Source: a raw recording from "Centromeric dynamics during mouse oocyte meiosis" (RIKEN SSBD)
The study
The collection holds confocal time-lapses of mouse oocytes on SUMO, PIAS ligases, Sgo2 and PP2A at centromeres, and on centromeric cohesion. Rec8 is the meiotic cohesin subunit that separase cuts.

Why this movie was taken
It is one of several recordings of two matching fusions, with a cleavable or a non-cleavable Rec8 fragment. This oocyte expresses mEGFP-Rec8f(nc)-mCherry-CENP-C, by its name the non-cleavable version. CENP-C places it at kinetochores. By the apparent design, cutting the linker would separate mEGFP from mCherry. Left: fluorescence, maximum projection of 5 planes 3.9 µm apart; green is probably mEGFP and magenta mCherry, with overlap whitish (the archive's colour key seems copied from another set). Right: transmitted light, middle plane. 193 frames, about 2 min apart, 0 to 383.2 min; 0.138 µm per pixel, each panel 35 µm wide. The stage at the first frame is not recorded. Widely spaced planes may miss or dim spots. Whole-field jumps are probably re-centring. Images are smoothed, contrast is fixed per channel and bleaching is uncorrected, so fading alone is ambiguous.
Question the movie was meant to answer (inferred): how do the mEGFP and mCherry signals at kinetochores behave over time with this version of the linker?

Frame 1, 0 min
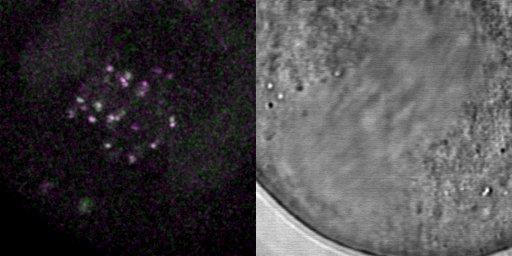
The oocyte is in meiosis I, most likely in metaphase, with its spindle already beside the cortex. Roughly twenty kinetochore spots or close pairs scatter over about 14 µm without forming a clear plate. They lie within a smooth, faintly striated zone that excludes the granular cytoplasm and reaches toward the nearby cortex, probably the spindle region. Scatter of this kind does not rule out alignment, because stretched bivalents hold their kinetochores apart on both sides of the equator, but late prometaphase remains possible. No nuclear outline is evident, so the envelope has probably broken down.

In mouse meiosis I, 20 bivalents each present two fused sister-kinetochore pairs, so widely spaced planes probably miss some of the expected 40. Rec8 cohesin holds the bivalents together. Once chromosomes are properly attached, APC/C destroys securin and cyclin B, and separase cuts Rec8 along the arms. Centromeric Rec8, shielded by Sgo2–PP2A, normally lasts until meiosis II.

Here CENP-C anchors the sensor at kinetochores. Cutting a cleavable linker should release mEGFP and leave mCherry-CENP-C; this non-cleavable version should keep both, making it the control for bleaching and turnover. Most spots now carry both fluorophores, though their balance varies, as expected of a largely intact sensor. Two diffuse, mEGFP-richer patches near the cortex lie away from the kinetochores; their identity is unclear, perhaps aggregates or autofluorescence.

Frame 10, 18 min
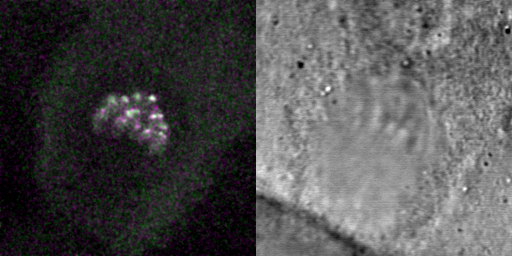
The oocyte has gone through anaphase, most likely anaphase I, and is sorting one chromosome set into a polar body. By 6 min the kinetochores have split into two groups about 12 µm apart. They are roughly 18 µm apart at 8 min, 25 µm at 10 min and nearly 30 µm at 12 min, so they part at some 3 µm/min, probably driven largely by spindle elongation. At 12 min the outer set lies beyond a dark furrow-like band at the cortex. By 18 min only the retained set is in view after re-centring, bunched into a cap at the inner end of the smooth spindle zone.

Such separation implies that separase has been activated and has cut the endogenous arm Rec8. Yet both sets keep mEGFP together with mCherry at their kinetochores, as expected if the linker resists cutting.

The retained set also brightens: by 18 min its summed mEGFP and mCherry have each at least doubled since 6–10 min. Crowding alone cannot raise a summed signal, so the chromosomes are probably gaining sensor, although refocusing with the re-centring may contribute.

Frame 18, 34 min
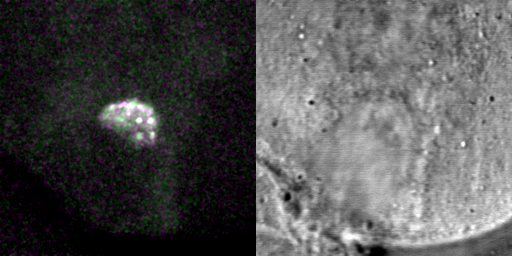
The retained chromosome set is gathering into a tighter mass as the oocyte moves through telophase I, while polar-body cytokinesis appears to be advancing. The kinetochore group shrinks steadily from about 10 to 8 µm across, passing from a loose cap through a curved crescent to a compact dome in which individual kinetochores are harder to tell apart. The group's convex side faces away from the cortex, as expected if kinetochore fibres have drawn it toward the inner pole.

The smooth spindle zone narrows beside it, and from about 28 min dark granules collect at a cortical notch near its outer end. Probably an actomyosin furrow is squeezing the midzone there, although full closure is not visible.

Mouse oocytes normally enter meiosis II without rebuilding a nucleus, and none is evident here. The set keeps gaining signal: summed mEGFP and mCherry rise together by about 70% between 18 and 34 min, at the kinetochores and in the glow between them. Crowding cannot explain a summed rise, so more sensor is probably loading onto kinetochores and nearby chromatin, perhaps as Cdk1 activity falls on exit from meiosis I; better focus could add a little. The two fluorophores stay in step through the separase-active window, supporting an intact linker.

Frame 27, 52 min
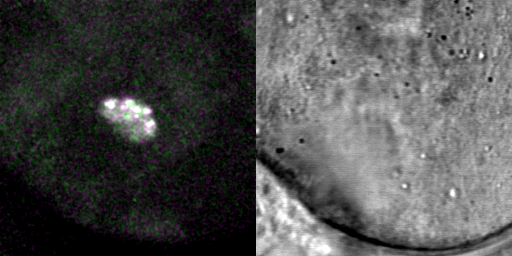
The oocyte appears to be finishing polar-body cytokinesis. At 34–36 min its boundary beside the outer spindle zone is ragged and crowded with granules. By 44 min dark, smooth cortex borders a remaining gap there, and by 52 min the border looks continuous in this plane. An actomyosin ring has probably closed around the midzone, although a thin midbody bridge could persist unseen. The granular body beyond is probably the polar body, but its chromosomes are not in view.

The retained chromosomes pass from a crescent to a filled oval, still about 8–9 µm long. Bright kinetochores concentrate on its inner side, with diffuse signal toward the cortex. This polarity fits kinetochores leading and arms trailing, with some sensor on chromatin. Sensor signal levels off from about 42 min, at some three times its level in anaphase or more, since the brightest kinetochores now exceed the display range. In other mouse oocytes, interkinesis with partial chromosome decondensation begins about 40 min after anaphase I onset [PMC6680117], so this plateau probably marks that pause.

The oocyte still shows no nucleus. Its kinetochores keep both mEGFP and mCherry, with no selective mEGFP loss, as an uncut linker predicts.

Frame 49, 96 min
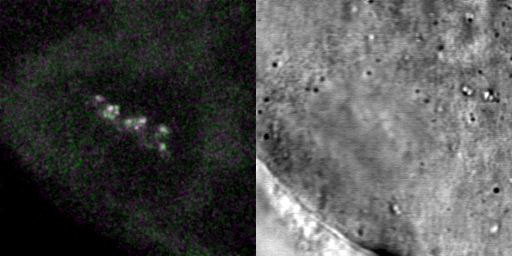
The oocyte is moving directly into meiosis II, rearranging its retained chromosomes from the telophase mass without a visible nucleus. The kinetochores stay in a compact oval until about 60 min, loosen by 66–74 min, then form a narrower band at 82 min and a broken row about 12 µm long at 96 min. The row lies roughly parallel to the nearby cortex, inside a smooth zone that is now more rounded around it. Microtubules are probably building the second spindle around the chromosomes; rotation of the mass to an edge-on view could produce part of the narrowing. At about 60–74 min thin straight fibres cross the zone between the mass and the polar-body border, perhaps the last midzone bundles of the first spindle.

The chromosomes lose most of the sensor gained after anaphase. Both signals start falling at about 64 min and drop fastest between 76 and 88 min, to roughly a third of the plateau, too fast for steady bleaching. The glow between kinetochores fades as well. Other mouse oocytes begin prometaphase II about 80 min after anaphase I onset [PMC6680117], so re-entry into M phase is the likely trigger, although focus may contribute. mEGFP and mCherry fall in proportion, which fits sensor leaving as a whole and not linker cleavage.

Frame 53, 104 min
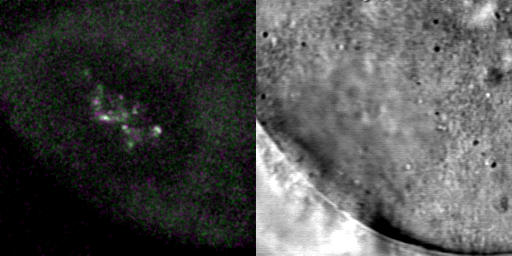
The oocyte is probably in prometaphase II, with its chromosomes still moving rather than held in a stable plate. The kinetochore row loosens over these 8 min. It stays about 12 µm long, but widens from roughly 2–3 to 4–5 µm, and by 102–104 min some kinetochores lie off the main line and one faint spot sits beyond its end. The row was therefore not a settled plate; in other mouse eggs congression in meiosis II takes about 70 min [PMC6680117], which would still be under way here.

Microtubules are probably capturing, pulling and releasing sister kinetochores while the spindle becomes bipolar, though tilting of the group could add to the apparent broadening. The smooth zone still surrounds the chromosomes and excludes the diffuse cytoplasmic fluorescence, consistent with a developing spindle.

Kinetochores lean toward mCherry at 98 min and toward mEGFP at 100 min, then show both again. This reversible change is probably noise or motion between channels, not linker cutting. Both fluorophores remain at kinetochores, as the non-cleavable design predicts.

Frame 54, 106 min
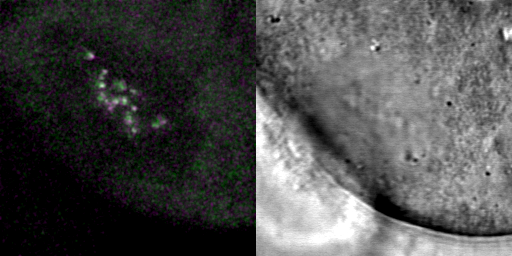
The oocyte still looks to be in prometaphase II, and its kinetochores have not visibly advanced toward a plate. The kinetochores and the cortex shift together by about 2 µm, and the cytoplasmic granules in view change as well, so most of this step is probably re-centring and refocusing rather than chromosome travel.

Against the cortex, the kinetochore group remains a loose band about 4–5 µm wide. It spans roughly 13–14 µm because the outlying kinetochore, faint at 104 min, is now distinct beyond one end. It was therefore probably already there and is now nearer a focal plane, not newly thrown off the spindle.

Individual kinetochores are easier to separate, and the bright spot at the opposite end now looks like a close pair about 1 µm apart. These could be sister kinetochores under tension, but neighbouring chromosomes fit equally well. mEGFP and mCherry both persist, with mixed spot-to-spot balance and no consistent mEGFP loss, so linker cutting is still not indicated.

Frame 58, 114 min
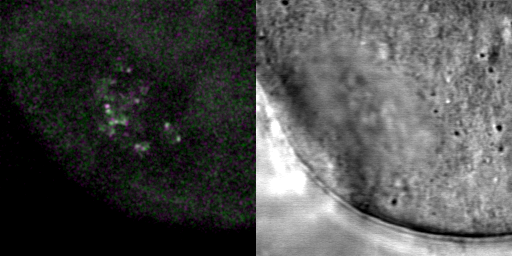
The oocyte remains in prometaphase II, and its kinetochores are further from a narrow plate than at 106 min. The main group broadens mostly from 110 min, from about 4–5 to 6 µm. By 114 min it is an open arc, with one cluster about 4 µm away on the side facing the oocyte interior.

Unstable microtubule attachments may be moving chromosomes around a spindle that is still organising. However, the cortical texture and granules also change progressively, so the oocyte may be rolling or drifting in focus, turning a tilted chromosome belt more face-on. These frames cannot separate the two. The outlying kinetochore at the other end fades and returns without clear net travel, as focal changes would predict.

The detached cluster resolves into several spots at 112 min, which weakens the earlier idea of a single sister pair under tension. Kinetochores look dimmer at 114 min, but mEGFP and mCherry both persist, again without selective mEGFP loss.

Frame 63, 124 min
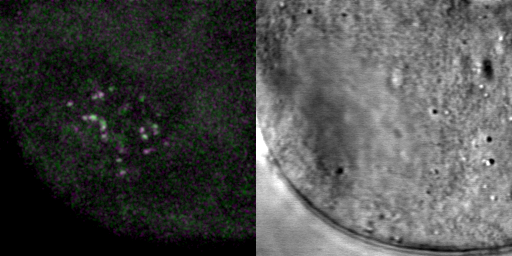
The oocyte remains in prometaphase II, its kinetochores spread more widely than at 114 min and without an edge-on plate in view. From 116 to 122 min the main group opens from an arc into a loose, roughly round field about 12–13 µm across. The cluster that lay apart toward the oocyte interior dims around 120 min, then reappears and is no longer clearly isolated.

Kinetochores are probably still exchanging microtubule attachments on an unfinished spindle. But a tilted chromosome belt turning face-on would look similar, and the surroundings favour some rolling or refocusing: the granular cytoplasm between the smooth spindle zone and cortex widens while its texture changes. Spots also reshuffle too much between frames for reliable tracking.

Several close pairs at 124 min could be sister kinetochores held by centromeric cohesion, though chance neighbours remain possible. Individual spots fluctuate in mEGFP–mCherry balance, yet both fluorophores persist, giving no sign of linker cutting.

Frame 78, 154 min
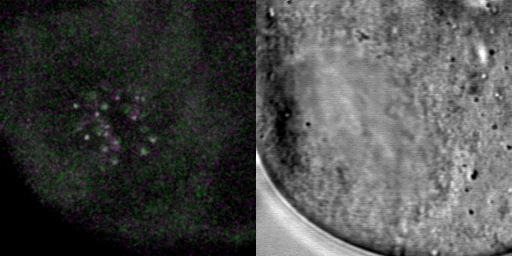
The oocyte's chromosomes have settled into an open ring in meiosis II, probably within a developing spindle. At 134 min the kinetochores form two rough rows about 5–6 µm apart, but the rows do not move further apart as anaphase II would require. By 144–154 min the kinetochores surround a sparse centre a few micrometres wide, and the group has tightened modestly from about 13 to 11 µm.

A ring could be a metaphase plate seen obliquely or chromosomes arranged around the spindle. Mouse oocytes make such a prometaphase belt in meiosis I, but 3D tracking in other mouse eggs found none in prometaphase II [PMC6680117], so a tilted or face-on, still loose plate is the better guess. In those eggs congression ended about 150 min after anaphase I onset, roughly the time reached here. Tilt or refocusing is also suggested by the granular cytoplasm beside the spindle zone, which keeps changing.

Kinetochore signal declines only slightly over this half hour, as slow bleaching would give. The mEGFP–mCherry balance leans toward mEGFP at 128 min, then is mixed; without sustained mEGFP loss, linker cutting remains unsupported.

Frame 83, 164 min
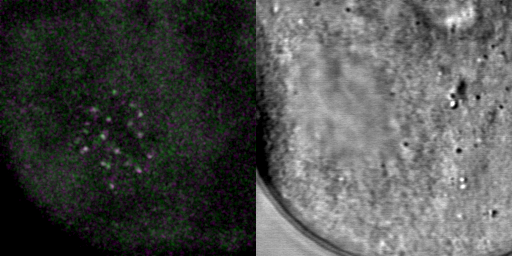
The oocyte probably still has its chromosomes gathered within a meiosis II spindle, with neither an edge-on plate nor anaphase II visible. The kinetochores keep reshuffling, but the group stays open and about 10–11 µm across through 162 min, with sparse areas inside it. At 164 min it measures about 13 µm along one axis, mostly because one kinetochore stands out at each end. The one nearer the cortex was already visible, so this is not organised poleward separation.

An open group persisting for some 20 min slightly favours a real chromosome arrangement over a chance scatter, and a loosely aligned plate seen tilted or face-on would explain it. By 164 min the smooth zone looks shorter and more clearly bounded by granular cytoplasm, and some kinetochores project beyond it. The spindle is probably tilted out of this plane, though refocusing could contribute.

Kinetochores lean toward mEGFP at 158 min and mCherry at 160 min, then mix again. A reversal within two minutes points to noise or motion between channels, not linker cutting.

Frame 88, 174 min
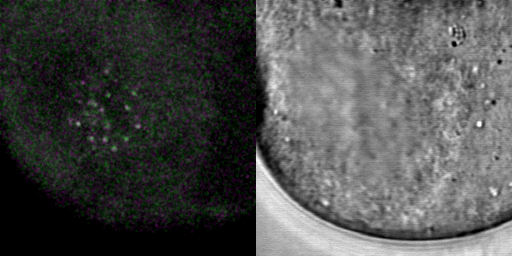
The oocyte has made no clear step towards an edge-on plate or anaphase II. Its kinetochores still form an open ring or scatter, with an arc on the interior side a few micrometres from the denser cortical side. That gap does not widen consistently. The 13 µm span at 164 min falls back to about 10–11 µm, briefly lengthening at 168 min, as expected of individual kinetochores shifting or entering focus rather than chromosome sets separating.

The smooth zone nearly vanishes at 166 min, returns at 168 min, and by 174 min encloses essentially the whole group. A spindle would not disassemble and rebuild that quickly, so the shortening and projecting kinetochores noted at 164 min probably reflected focal depth. The kinetochores therefore probably remain within the spindle region, their microtubule attachments still adjusting.

Several kinetochores lean towards mEGFP at 174 min. With mEGFP persisting, linker cutting remains unsupported.

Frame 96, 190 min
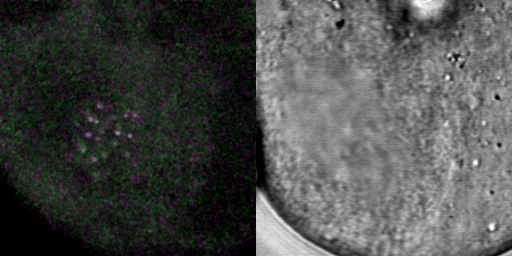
The oocyte shows no sustained progress this time: its kinetochores keep rearranging but form neither an edge-on plate nor two separating sets. The group stays about 9–11 µm across, with its gaps changing place between frames. At 190 min it is looser in the middle, with kinetochores on either side, but this does not build from an earlier, widening split. The roughly 3 µm shift of the group is shared by cortex and granules, so it is not spindle migration.

The smooth zone persists around most kinetochores, supporting a maintained spindle region. Unfertilised mouse eggs normally arrest at metaphase II because Emi2 restrains APC/C, keeping separase inactive and centromeric Rec8 uncut. The absence of anaphase here fits that arrest, but also slow prometaphase; a tilted or face-on plate cannot be excluded.

Many kinetochores lean towards mCherry at 176 min, are more mixed at 180–188 min, then lean that way again at 190 min. mEGFP remains at several, so linker cutting is still unsupported.

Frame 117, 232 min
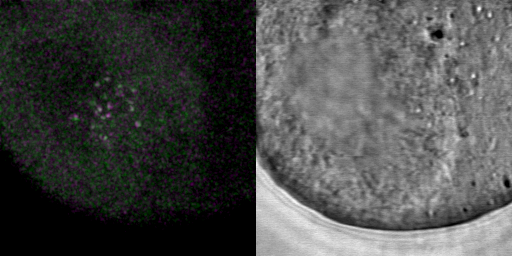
The oocyte is holding in meiosis II, with no anaphase and no clear plate over another 42 min. Its kinetochores keep reshuffling within a group that varies only between about 8 and 10 µm across. By 232 min many lie in a main cluster about 6 µm wide, with one kinetochore on each side, but the two do not lead sets apart. The group and nearby cortex shift together, so no migration is evident.

The longer absence of separation modestly favours metaphase II arrest over slow prometaphase, although persistent attachment errors could look the same. The clearest part of the smooth zone, which also excludes diffuse fluorescence, repeatedly extends to one side of the kinetochores. A tilted spindle could place one half in the focal plane and show its plate obliquely as a scatter.

Kinetochores lean towards mCherry at 204 and 218 min, but many carry both fluorophores at 232 min, so sustained mEGFP loss, and thus linker cutting, remains unsupported.

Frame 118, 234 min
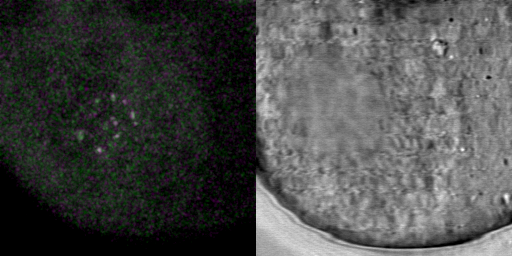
The oocyte is still holding in meiosis II, and this two-minute step brings neither a plate nor anaphase. The kinetochores and cortex shift together by about 2.5 µm, and the cytoplasmic granules change pattern throughout, so re-centring and refocusing explain most of the difference. The kinetochore group stays about 8 µm across.

The main cluster looks sparser, and of the two kinetochores that flanked it, only one is still clearly identifiable. Some kinetochores have probably slipped between focal planes, which supports reading that pair as individual chromosomes rather than leaders of separating sets. The smooth zone still contains most of the group and extends beyond it on one side, consistent with a maintained spindle seen obliquely.

The remaining flanking kinetochore changes from mCherry-leaning to mEGFP-leaning. Linker cutting would not restore mEGFP so quickly, so this is probably noise or motion between channels, and the sensor still appears intact.

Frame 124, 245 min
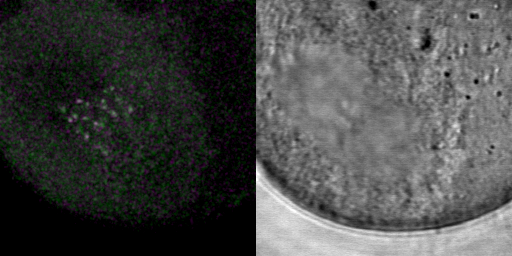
The oocyte now shows what is probably a bipolar meiosis II spindle, lying roughly parallel to the nearby cortex with its chromosomes near the middle. At 238, 240, 243 and 245 min the smooth zone extends on both sides of the kinetochores, about 25 µm long in all. Mottled structures in its middle overlap the kinetochore group and are probably chromosome bodies. At 236 and 241 min one half is largely lost from view, so the spindle is moving through focus rather than repeatedly growing. This strengthens the earlier suggestion that the one-sided zone was half of a tilted spindle.

The kinetochores remain a loose group about 9–10 µm across, partly arranged as a broad band across the spindle. Chromosomes near the equator without separation make metaphase II arrest more likely, although incomplete alignment remains possible.

Kinetochores lean towards mEGFP at 240 min, towards mCherry at 241–243 min, and are mixed at 245 min, so linker cutting remains unsupported.

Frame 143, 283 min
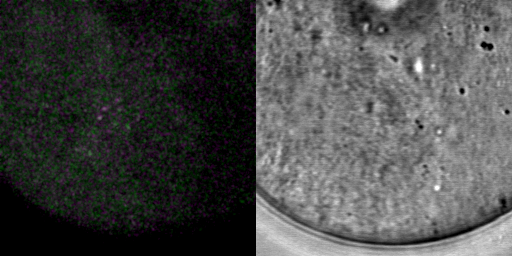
The oocyte is still holding in meiosis II. Its spindle persists and its chromosomes do not separate through 277 min, after which most of the spindle appears to leave focus. The kinetochores stay a loose group about 8–10 µm across. The smooth spindle zone extends on both sides of them at 257, 263 and 271 min but is one-sided at 251 and 277 min, as a tilted spindle moving through focus would look.

At 283 min the zone is gone and only a few kinetochores stand out. Cytoplasmic granules change across the field, and a dark structure seen in part at 251 min returns, so a large focal shift is more likely than spindle disassembly or kinetochore loss. Anaphase cannot be judged from this frame alone, but the earlier stability still favours metaphase II arrest.

Kinetochores lean towards mCherry at 251 min but are balanced again by 277 min, and through then those marked by mCherry still carry mEGFP on average. At 283 min the clearest ones lean towards mCherry, yet too few are in focus to judge. Linker cutting remains unsupported.

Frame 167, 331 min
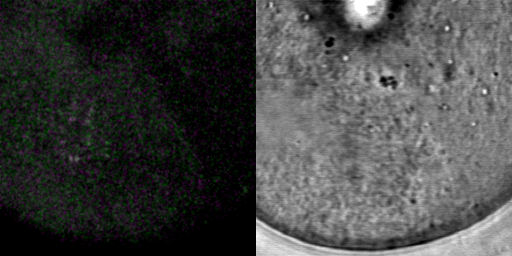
The oocyte is still holding in meiosis II, and its spindle had not disassembled when it dropped from view at 283 min. The smooth spindle zone is still missing at 291 min. It returns on one side of the kinetochores at 299–307 min, spans both sides by 315–323 min, then becomes mostly one-sided again at 331 min. Cytoplasmic granules and cortical texture change with it, so slow rolling or focal drift probably moves a persistent, tilted spindle through the plane.

The kinetochores stay within about 8–9 µm. At 331 min they form an uneven band, about 8 by 5 µm, across the probable spindle axis, with two rough columns some 2–3 µm apart. These could be sister kinetochores across an imperfect plate, but could equally be chance alignment, and no progressive separation is seen. Metaphase II arrest remains the likeliest reading.

Kinetochores lean towards mCherry at 291 and 315–323 min, yet several show both fluorophores at 331 min. Single frames now scatter widely as the signals near noise, but on average mEGFP still stands above background where mCherry marks kinetochores. That is not the sustained loss linker cutting would leave.

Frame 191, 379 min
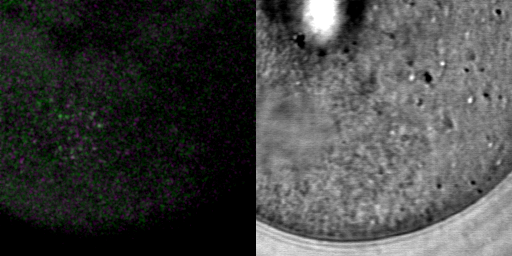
The oocyte is still holding in meiosis II, about six hours after anaphase I, with no sign of anaphase II. Its kinetochores stay within a loose group about 6-8 µm across. The two rough columns at 331 min do not persist or move apart, so they were probably chance alignment rather than sister kinetochores separating.

The smooth spindle zone is clear on one side of the group at 347, 363 and 379 min, but faint or nearly absent at 355 and 371 min. Cytoplasmic granules switch contrast or vanish with it, so a tilted spindle is probably passing through focus, not disassembling. This long hold fits metaphase II arrest, in which Emi2 normally restrains APC/C, although poor alignment cannot be excluded.

Kinetochores lean towards mCherry at 355-371 min, but several carry clear mEGFP at 379 min, again arguing against linker cutting. Without anaphase II, anaphase I remains the only separase-active window seen here.

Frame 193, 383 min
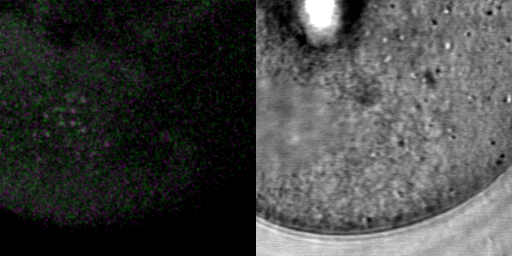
The oocyte ends the recording still in meiosis II, its chromosomes unseparated beside a persistent spindle region. The kinetochores form a main cluster about 6 µm across, with a few spots just outside it on the cortical side. These stretch the group to about 10 µm, but they do not lead a second set away and are probably chromosomes coming into focus. The smooth spindle zone remains, while the kinetochores and cortex shift together, so no spindle migration is evident. Metaphase II arrest is still the likeliest state, though a tidy plate was never shown.

Several kinetochores still carry both mEGFP and mCherry, over six hours after anaphase I, although both are dim. This late persistence says little about the linker: in a recording of the set with the cleavable linker, mEGFP falls selectively at anaphase I but is back at kinetochores about an hour later, probably on newly loaded sensor. The informative moment is anaphase I itself, when the cleavable sensor's mEGFP share drops by more than half and this oocyte's does not.

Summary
In meiosis I, separase cuts arm Rec8 so that homologous chromosomes part, while Sgo2–PP2A normally protects centromeric Rec8 until meiosis II. Here CENP-C holds the Rec8 sensor at kinetochores. The oocyte begins around late metaphase I, with scattered kinetochores (0 min). Two sets are apart by 6 min and lie nearly 30 µm apart by 12 min. The retained set compacts by 34 min while its mEGFP and mCherry both rise about threefold, and the polar-body border looks closed by about 52 min.

With no visible nucleus re-forming, the sensor signal plateaus at 42–62 min, then falls, fastest at 76–88 min, as the chromosomes loosen and make a short-lived row (96 min). These times match interkinesis and prometaphase II in other mouse oocytes [PMC6680117]. The row broadens from 104 min, becoming an open ring by 144–154 min. A smooth spindle zone about 25 µm long, intermittently in focus, extends on both sides of the kinetochores at 238–245 min. The group narrows from about 13 to 6–10 µm but never shows a clear edge-on plate or anaphase II by 383 min. Metaphase II arrest is likely, though incomplete alignment remains possible.

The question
With this linker, mEGFP and mCherry stay together. Their ratio at kinetochores, on the display scale, is about 0.9 before and during separation (0–14 min) and 1.0 afterwards (16–84 min), so mEGFP is not selectively lost across the one separase-active window, itself inferred from anaphase. In a recording from the set with the cleavable linker, the ratio falls from about 1.04 to 0.44 around anaphase I while mCherry stays, so separase can reach this site and such a loss would have been seen. That supports a linker that resists cutting, though it is one oocyte of each kind. Later, both signals fade and single frames lean either way (mEGFP at 240 min, mCherry at 291 and 355 min), with averages near 0.9–1.0. Late persistence is not informative, because the cleavable sensor also regains mEGFP within about an hour, probably by loading new sensor.

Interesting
1. Sensor gathers on the retained chromosomes after anaphase I (18–42 min) and leaves at meiosis II entry (64–88 min), both fluorophores together. Another non-cleavable oocyte brightens and fades likewise, and the cleavable one also loses sensor after interkinesis. CENP-C or the fusion may bind chromatin when Cdk1 activity is low; that cause is a guess. Dense stacks, labelled chromatin, Cdk1 inhibition and a CENP-C fusion without Rec8 would test it.

2. Kinetochores form a row at 96 min, then spread into a ring by 144–154 min. A tilted plate may have turned, or chromosomes may surround the spindle, though no belt was found in prometaphase II of other mouse eggs [PMC6680117]. The sequence is fairly certain, its cause is not. Labelled microtubules and dense 3D stacks would distinguish these.

3. Diffuse cytoplasmic fluorescence is present in both channels, and is stronger at 104 min than at 0 min, more so for mEGFP. It could be unbound sensor or autofluorescence; mEGFP-rich cytoplasm also appears late in the other oocytes with either linker, so it is not evidence of cutting. Confidence is low. Uninjected oocytes would separate these.

